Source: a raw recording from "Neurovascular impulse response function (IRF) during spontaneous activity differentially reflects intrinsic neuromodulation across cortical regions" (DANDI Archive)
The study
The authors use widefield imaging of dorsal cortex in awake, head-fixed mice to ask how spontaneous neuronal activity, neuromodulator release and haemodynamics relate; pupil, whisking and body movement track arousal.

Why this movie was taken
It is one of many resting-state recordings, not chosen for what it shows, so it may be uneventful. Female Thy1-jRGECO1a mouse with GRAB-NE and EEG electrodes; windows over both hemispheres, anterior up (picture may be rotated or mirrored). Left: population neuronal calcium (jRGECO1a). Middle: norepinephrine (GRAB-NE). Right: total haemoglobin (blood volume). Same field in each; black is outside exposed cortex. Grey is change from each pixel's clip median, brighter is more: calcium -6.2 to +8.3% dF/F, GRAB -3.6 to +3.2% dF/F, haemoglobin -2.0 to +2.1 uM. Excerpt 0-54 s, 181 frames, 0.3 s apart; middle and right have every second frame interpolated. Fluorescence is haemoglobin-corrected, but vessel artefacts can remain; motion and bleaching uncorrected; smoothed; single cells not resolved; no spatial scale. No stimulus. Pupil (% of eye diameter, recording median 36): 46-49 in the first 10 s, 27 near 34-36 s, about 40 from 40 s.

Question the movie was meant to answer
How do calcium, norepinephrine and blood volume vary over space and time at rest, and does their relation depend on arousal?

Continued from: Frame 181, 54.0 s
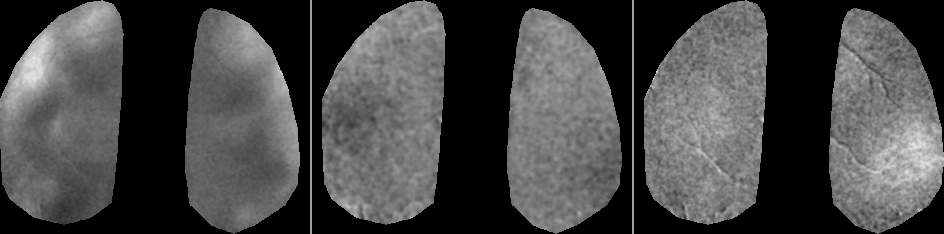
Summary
Cortical neurons, locus coeruleus norepinephrine and vascular tone interact here on different spatial scales. Without any stimulus, neuronal calcium shifted within tenths of a second to seconds among recurring networks, often paired across the midline but unequal. These included anterolateral foci (10.2, 20.7, 27.0, 45.3, 51.3 s), lateral, probably sensorimotor, cortex (19.2, 28.2, 36.6, 40.8, 46.8 s) and central-medial cortex (22.2, 36.9 s). Twice much of cortex fell silent for a few tenths of a second (33.3, 53.1 s), like down states.

Blood volume combined a fluctuation shared by both hemispheres, about two thirds of its variance, with local gains trailing calcium by about 0.9-1.2 s (19.2-19.8, 25.8, 29.4, 46.2-46.8, 53.1-54.0 s), as arteriolar dilation would. Its largest surges (18.6, 37.8-38.4 s) followed strong lateral or central firing.

GRAB-NE was mostly brain-wide. It averaged about +0.7% in the first 12 s with the pupil wide, fell to about -1.1% at 18-21 s and again at 34.5-39 s as the pupil narrowed, and returned to near its median after re-arousal. Faster swings (24.0, 39.6, 51.0 s) mirrored blood volume and were often vessel-lined.

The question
Partly. Calcium was patchy and fast, while GRAB-NE and blood volume were largely shared between hemispheres (correlations above 0.9). Once each frame's average was removed, blood volume resembled calcium from about a second earlier through most of the clip (r about 0.6; near zero at unrelated times), so local coupling was the rule; it failed mainly at 7.8-10.2 s and after the brief burst at 46.8 s. A local part plus a shared, pupil-related part has also been described in awake mouse visual cortex (PMC4922613).

GRAB-NE followed the pupil over seconds (r 0.77), but with only one arousal cycle. Blood volume moved opposite to GRAB-NE, as constriction could produce, but at zero lag and without GRAB-NE leading. A control mouse with a norepinephrine-insensitive sensor showed fast steps too, up to 1.8%, but not this opposition, so neither constriction nor artefact is excluded.

Local coupling was weakest at the widest pupil (r about 0.4) and stronger at small ones (0.65-0.7), but calcium contrast was also larger then. Another recording of this mouse, with pupil 28-59%, showed no such dependence. In other work coupling is tighter in NREM sleep than awake rest (PMC7758068). Dependence on arousal is thus unproven here.

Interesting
1. One hemisphere gained nearly twice as much local blood per unit calcium, and did so in two other recordings of this mouse. Arterial supply, baseline tone or preparation could differ. I am confident of the asymmetry, not its cause. Stimulating each side equally while measuring arteriole diameter would test it.

2. Anterolateral foci kept reigniting in the same places, and dominance could switch sides. Callosal or thalamic input may recruit paired circuits while local excitation sets their strength. I am confident of the recurrence, unsure of the mechanism. Silencing one focus or callosal fibres while imaging the other would test it, alongside whisker and body tracking.

3. GRAB-NE dipped locally about 1.2 s after neurons fired, deepest in the lateral cortex of the hemisphere with the smaller blood response (19.8, 29.4, 36.0 s). Norepinephrine might be withdrawn locally, but if blood volume is underestimated on that side, undercorrected absorption would explain both. I have low confidence in local release control. A ligand-insensitive GRAB mutant in the same windows, and imaging locus coeruleus axons, would separate them.

